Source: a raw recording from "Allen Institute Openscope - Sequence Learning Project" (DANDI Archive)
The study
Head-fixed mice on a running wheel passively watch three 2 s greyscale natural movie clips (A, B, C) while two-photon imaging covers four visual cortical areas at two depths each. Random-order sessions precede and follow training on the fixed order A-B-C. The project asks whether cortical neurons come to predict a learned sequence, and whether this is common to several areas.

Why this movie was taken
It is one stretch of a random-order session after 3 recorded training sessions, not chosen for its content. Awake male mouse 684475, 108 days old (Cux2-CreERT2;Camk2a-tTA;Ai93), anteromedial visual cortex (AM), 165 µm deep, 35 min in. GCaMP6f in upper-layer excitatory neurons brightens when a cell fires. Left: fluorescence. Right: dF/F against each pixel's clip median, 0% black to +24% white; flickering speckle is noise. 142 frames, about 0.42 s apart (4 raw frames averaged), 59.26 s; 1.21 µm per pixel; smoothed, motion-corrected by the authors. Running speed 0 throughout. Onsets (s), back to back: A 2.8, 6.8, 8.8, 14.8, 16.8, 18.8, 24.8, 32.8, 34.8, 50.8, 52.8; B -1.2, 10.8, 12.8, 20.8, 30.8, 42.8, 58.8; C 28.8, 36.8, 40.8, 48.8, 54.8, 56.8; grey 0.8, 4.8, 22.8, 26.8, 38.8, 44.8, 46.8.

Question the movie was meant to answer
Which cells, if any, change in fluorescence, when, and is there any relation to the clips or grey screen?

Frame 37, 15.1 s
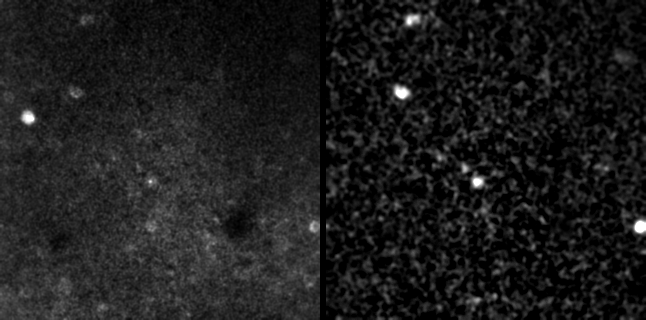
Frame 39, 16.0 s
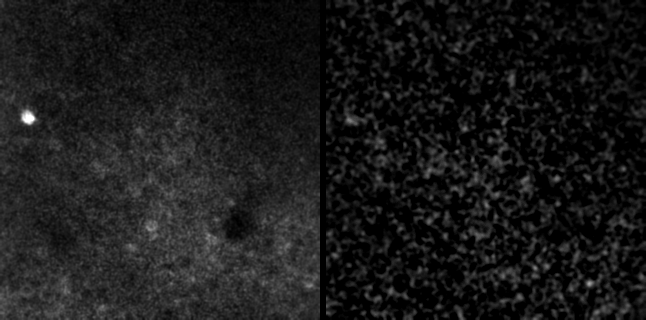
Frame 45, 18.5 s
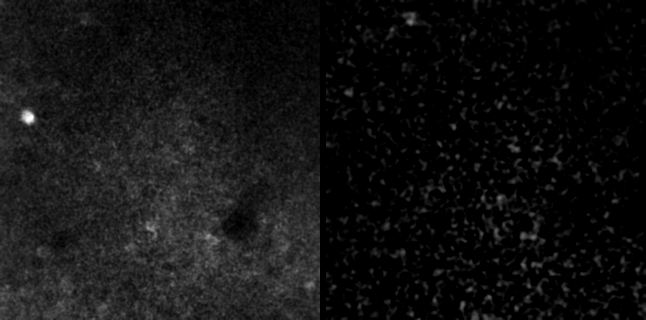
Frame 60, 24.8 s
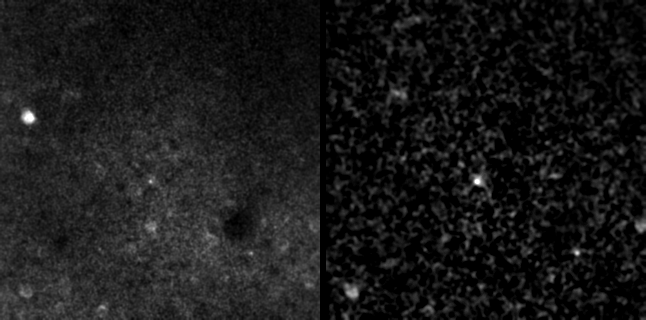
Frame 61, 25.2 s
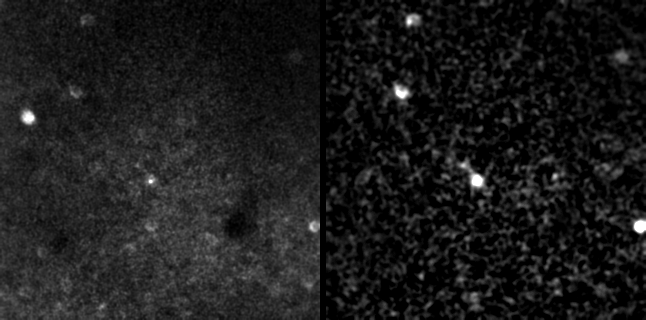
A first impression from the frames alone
The A onset ensemble fails as a group on two successive A clips while other A-active neurons keep firing. Seen: the core members answer A at 14.8 s, then stay at background at 16.8 and 18.8 s. In the same clips the lower-right soma fires (18.1 s, strongest at 20.2 s), the top-edge soma rises (18.5-18.9 s) and two vessel-side somata brighten at 17.2 s. The dropout is therefore shared by the ensemble but not by the whole field, which argues against closed eyes, lost stimulus or a general arousal fall as the sole cause. Second A clips in the three pairs (8.8, 34.8, 52.8 s) all evoked responses, so simple repetition suppression fits poorly. Inference: a shared upstream source or gating state for this subgroup switched off, perhaps with an alternative assembly active; adaptation deepening over a run of three A clips remains possible.

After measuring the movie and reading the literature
Movie-responsive cells skip two showings together
In one mouse, three to five visual-cortex cells that normally flash together at the start of a movie clip gave no clip-locked flash on two back-to-back showings; this looks like the low end of shared ups and downs in their responses, and its cause cannot be tested without eye and pupil data.

What is missing comes first: no eye, pupil or other-plane data could be examined, and no proven visual control cell is available during the failures. The cause is therefore untested.

What is seen: in this one-minute stretch from area AM, three core neurons fire within about half a second of the start of clip A on 9 of 11 showings, and hardly ever at the start of other stimuli (2 false positives in 57 cell-trials). All three miss the same two adjacent showings, at 16.8 and 18.8 s. Two weaker A-onset cells are less reliable (7 of 11). The upper-right one is silent on both failures but also on others. The top-edge one is silent on the first failure and has an event around the second, which began before clip onset. So the group failure is real for 3 of 3 core cells, and 0 and 1 of all five cells pass threshold.

Shift, focus and neuropil do not explain it, and the mouse was not running. Averaging four raw frames (0.42 s) blurs timing and may hide small responses but cannot remove transients of the usual size; motion correction and a single plane leave small axial shifts possible, though a stable template argues against them. The excerpt matters more: the pair was chosen after viewing one minute of a session over an hour long, with one A triple.

The core cells' amplitudes covary on successful trials as well (p=0.007), and in both other movies of this mouse, also after detrending. This makes the failures look like the low end of shared variability. Evidence against a recurring failure state: 0 of 6 failures the next day. On the training day no cell passes threshold on 4 of 10 A clips, without A-A repeats, but the cells are weak there.

The reader argued that other A-active cells kept firing, so vision was intact. Other cells do fire, but those at the vessel have one or two events, and neither they nor the lower-right cell are reproducibly A-onset-locked in other sessions. Activity outside the group is unrelated to A success: ordinary on both failures, almost absent on four successes. It cannot vouch for vision, nor does it show an alternative assembly. Averted gaze or lids remain a leading cause. Simple repetition suppression fits poorly (3 of 4 second clips respond), but deepening over three showings is open.

The nearest known result is gain-varying shared episodes in V1 movie responses (PMC8397750), with subset gain signals in V4 (PMC4758958). What is left is an instance in AM of one mouse. Three movies of other mice gave no comparable failure but were too weak to count against it. The full session with gaze and pupil, and the other planes, would decide.

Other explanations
1. Averted gaze, squint or eye closure for about 4 s (about 0.4 as the ultimate cause; overlaps with the best explanation). The needed test (eye video) is not available. FOR: adjacent clips, all onset-locked cells affected. AGAINST: other cells fire, but none is a proven visual control, and activity outside the group is unrelated to A success anyway, so this hardly counts.
2. Repetition adaptation (about 0.15). FOR: the only A triple holds both failures; second A is lower in 2 of 3 responding main pairs (7.2 to 6.6, 15.0 to 7.9). AGAINST: 6.8/8.8 s rises (5.3 to 14.8); second clips respond in 3 of 4 main cases and 2 of 2 next-day pairs; zero responses on 4 of 10 training clips without any A-A repeat. Not excluded for runs of three: n=1 triple.
3. Subgroup gating with an alternative assembly (about 0.1). FOR: normal activity outside the group on both failures (452, 474 pixels). AGAINST: the other cells fire at separate times (17.2, 18.1, 18.9, 20.2 s), and lower-right and vessel-side cells are not reproducibly A-onset-locked in the two other sessions.
4. Whole-field fall in activity (about 0.05). FOR: the field is quiet on 2 of the 4 zero-response training clips (89 and 21 pixels). AGAINST: it is normal on the other 2 (338, 327) and on both main-movie failures.
5. Motion, focus, averaging or display artefact (about 0.02): checks speak against it.

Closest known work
PMC8397750 (nearest; passages opened): mouse V1, repeated natural movie; response episodes are stable in time but vary in gain, and tensor components group neurons sharing an episode whose gain changes across trials. Same: clip-locked episode with shared varying gain. Differs: V1, weeks; no run of complete failures in the passages read. Left as new here: only an instance in AM, with 3 of 3 core cells missing two adjacent clips.
PMC4534383 (passages opened): multiplicative gain plus additive offset shared across the V1 population. Differs: whole population, gratings.
PMC4758958 (passages opened): monkey V4, several shared gain signals targeting subsets of neurons. Same: subset gain. Differs: attention task.
PMC13738441 (only a 1,608-character abstract text available): marmoset fixational eye movements account for nearly all shared variability; supports the gaze rival. Differs: foveal V1.
PMC8376248 (passages opened): mouse L2/3 visual ensembles keep members across days. Differs: gratings.
PMC6510533 (search abstract only): ongoing bilateral fluctuations explain evoked variability in mice. Differs: widefield.

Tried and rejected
Motion, focus, repeated frames. Neuropil dip. Simple second-in-a-row suppression. Lower-right and vessel-side cells as proof of intact vision (positions shifted by an estimated 3-5 px, so a missed cell is possible). My own first reading of the training day as clean joint failures in a quiet field: narrowed, since the earlier pixel count included the group itself and the zeros are 4, not 2, of 10, two of them in an active field. Clip-C late cell at (175,185) as control: no C clip near the failures. Other-mouse tests: underpowered.

